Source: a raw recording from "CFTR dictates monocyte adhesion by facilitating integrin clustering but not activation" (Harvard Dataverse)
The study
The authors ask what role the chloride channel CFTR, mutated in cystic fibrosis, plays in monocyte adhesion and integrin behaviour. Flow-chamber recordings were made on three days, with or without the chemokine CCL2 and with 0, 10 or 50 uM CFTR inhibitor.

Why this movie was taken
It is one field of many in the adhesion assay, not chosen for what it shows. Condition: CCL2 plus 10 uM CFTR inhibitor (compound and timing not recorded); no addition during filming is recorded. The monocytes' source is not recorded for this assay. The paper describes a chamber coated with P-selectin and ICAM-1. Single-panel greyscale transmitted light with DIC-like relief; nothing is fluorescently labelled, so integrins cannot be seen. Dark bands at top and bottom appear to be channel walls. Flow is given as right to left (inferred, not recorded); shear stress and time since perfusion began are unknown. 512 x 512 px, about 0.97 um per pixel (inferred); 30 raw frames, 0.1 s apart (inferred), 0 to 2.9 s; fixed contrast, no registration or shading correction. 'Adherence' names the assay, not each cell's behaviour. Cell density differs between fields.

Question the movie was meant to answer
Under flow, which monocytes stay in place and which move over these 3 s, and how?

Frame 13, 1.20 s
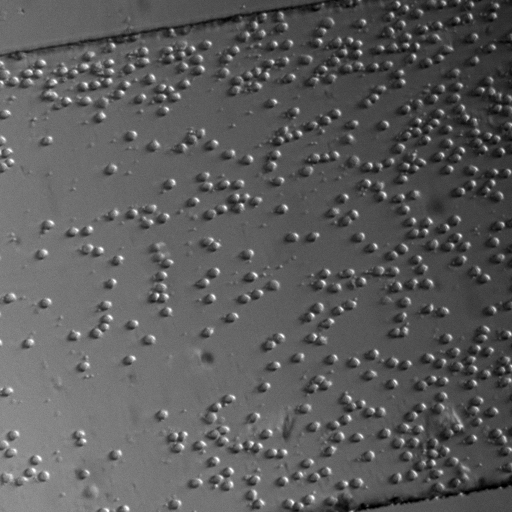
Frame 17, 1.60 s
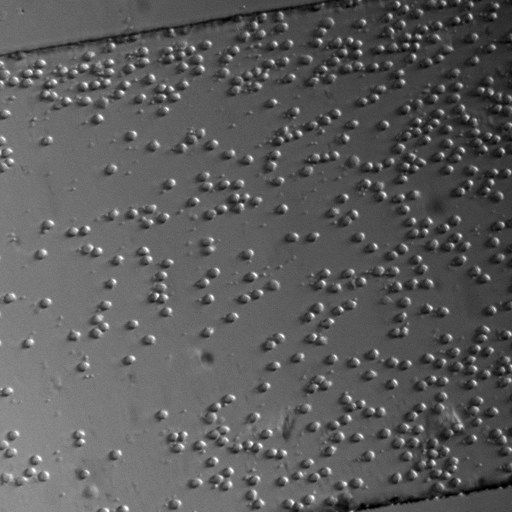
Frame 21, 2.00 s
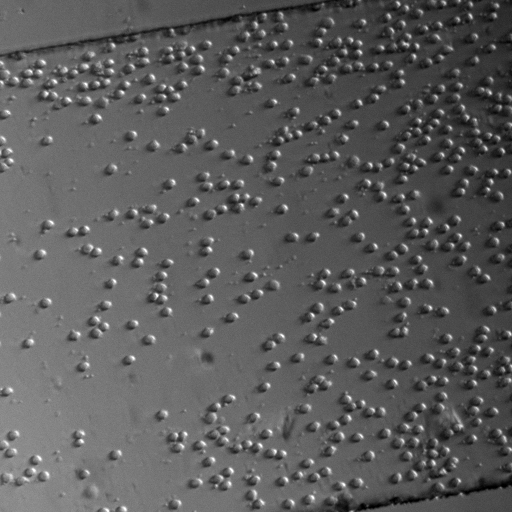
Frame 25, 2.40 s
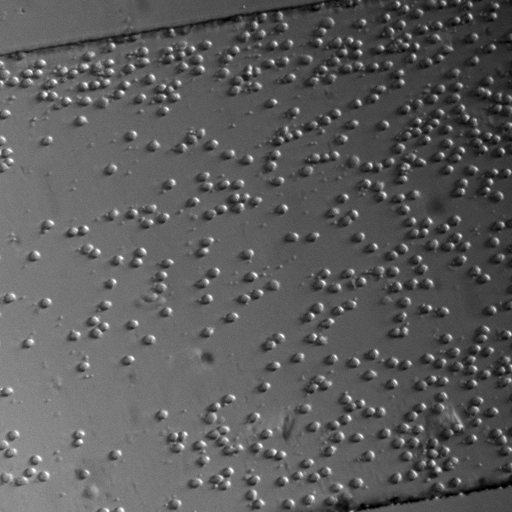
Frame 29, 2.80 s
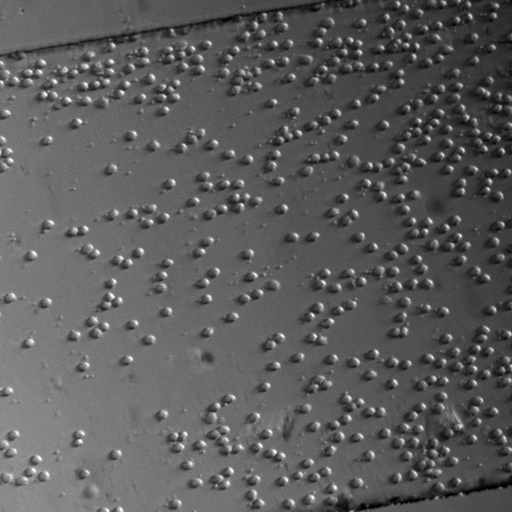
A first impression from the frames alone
Losses of hold in distant monocytes may bunch in time. Seen: the mid-channel cluster fails at 1.1 s, a cell far upstream near the upper wall pales and flies at 1.1-1.2 s, and a lower-wall cell skims at about the same time. Around 1.8 s a recaptured cell swings, a clump near the upper wall collapses and another cell there lets go. Around 2.3-2.4 s the isolated upper cell and the stack pair slip. Around 2.7 s the pair, the steady creeper and the recaptured cell move together. These sites do not touch. Inference: a shared cause such as a brief rise in shear (pump ripple, a bubble) may trigger bonds already near failure, rather than each cell failing independently. Chance bunching and selective noticing are real alternatives.

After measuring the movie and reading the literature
Monocyte slips seem to bunch; chance suffices
In this 3-second movie, cells held on a surface under flow sometimes slip at nearly the same moment in distant places, but not detectably more often than independent slips would, and we saw no sign of a shared surge in flow, although a weak one cannot be ruled out.

What could not be tested comes first: pump pressure, shear and free-particle speeds are unavailable, and the source paper could not be opened. The result is a null from one 3 s movie with about 30 slips.

Most monocytes here hold still; a minority creep, swing or slip. The first reader noticed slips at separated places falling together at about 1.1, 1.8, 2.3-2.4 and 2.7 s and suggested a shared surge in shear. The events are there, in raw frames with no projection. Two details change the reading: the lower-wall cell was travelling from 0.8 s and then reached a resting pair, and the mid-channel group was several touching, already creeping cells. Each is a local cascade.

Counting each site once, 31 onsets at 24 sites are not significantly bunched (variance/mean 1.40, p=0.067), and same-frame pairs over 60 px apart number 21 against 14.3 expected (p=0.059). That near-miss depends on the two touching groups: without them 21 onsets give 0.88 (p=0.72). Counting only downstream steps, 29 onsets give 0.71. The named frames hold 15 of 31 onsets, twice the average, but they were picked after looking: the richest four windows hold 18 against 16.5 by chance (p=0.25). Active frames over 3 px do reach p=0.034-0.048.

A surge should also push cells that did not let go. Velocities of 73 weakly held cells are uncorrelated at distance, although an artificial 0.02 px kick is visible; 283 arrested cells share at most about 0.006 px; 17 steady creepers are no faster in the named frames, where a 60% rise would be detected and 30% is borderline. One unexplained common kick in weak cells falls at 1.5-1.6 s, outside the bunches.

Other fields are less clean than I first reported. Pooled over six movies, all-direction steps are overdispersed (p=0.005-0.07 by setting). Much of this is upstream or sideways mismatches, and keeping downstream steps removes it (p=0.36-0.63), though that filter came afterwards. One of five fields, CCL2 plus 10 uM field 6, keeps p about 0.04, uncorrected, with image jitter.

The simplest account is independent bond failure, as expected for stochastic tether breakage, plus contact cascades. It remains inferred: a threefold rise in slip hazard would be caught only 34% of the time. Syringe pumps can pulse, so a weak ripple stays possible. Nothing here bears on CFTR or integrins. The study's 60 s recordings would be the right test.

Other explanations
1) Brief rise in shear (pump ripple, bubble): about 8%. For: four separated sites (mid-channel, x376/y99, x350/y138, lower wall) move within f12-13; field 6 keeps a marginal excess. Against: no in-phase kick in 73 weak or 283 arrested cells, no acceleration in 17 creepers. Surges of about 30% or less, or shorter than a frame, are not excluded; the tests that would settle it (free-particle speed, pump log) could not be run: too few free particles, no log.
2) Local coupling by collision or wake: seen within groups. As a link between far sites: about 5%; no travelling cell linking them was seen, but wakes are untested.
3) Measurement or acquisition artefact: template mismatches produced part of the pooled excess, and pixel-summed activity overweights groups. As the cause of the named main-movie events: about 3% (constant global shift; events visible by eye). Raw frames, no projection or averaging; the 3 s excerpt itself makes chance bunching easy to see.

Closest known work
Nearest opened: PMC4928115 (passages read): neutrophils rolling on P-selectin jump forward when one tether breaks, and several tethers of one cell can break within about 0.5 s. Same: jump-like slips on selectin. Differs: one cell's own tethers, neutrophils, side view; no field-wide timing. Left as new: nothing established, only an unsupported suggestion of synchrony.
PMC7013535 (passages read): stochastic catch-bond model with critical shear for detachment; one modelled cell.
PMC7231304 (passages read): syringe-pump pulses at low flow; makes the rival plausible; no cells.
PMC13685610 (passages read): later related paper citing the source work; nothing on event timing in the passages.
PMC3656870 (listing only, not opened): tethers as units of monocyte arrest.
Searches 24-26, 30 and 36 found no report of synchronous slips of separated leukocytes.

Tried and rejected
Pixel-summed activity has humps at f13-15, f25, f28-29, dominated by touching groups; rejected as evidence. Far-pair correlation against one median image was significant (0.023, p<0.001 in 73 weak cells; also 0.0098 in arrested cells); fitting frame to frame removed the weak-cell one (-0.004). The arrested-cell one is about 0.005 px of shared jitter. A fixed-window creeper curve peaked at 1.0-1.6 s (10 cells); a following window gave p=0.42 (17 cells). Pooled dispersion over six movies was partly mismatches.
Against me elsewhere: weak-cell correlation in CCL2 field 1 (p=0.003), not seen in 113 creepers (p=0.67); creeper modulation in NA+50 uM field 4 (p=0.011), a slow drift; in CCL2+10 uM field 1 the creeper test missed an injected +60% (p=0.16), so it says nothing there. A check gave no output.

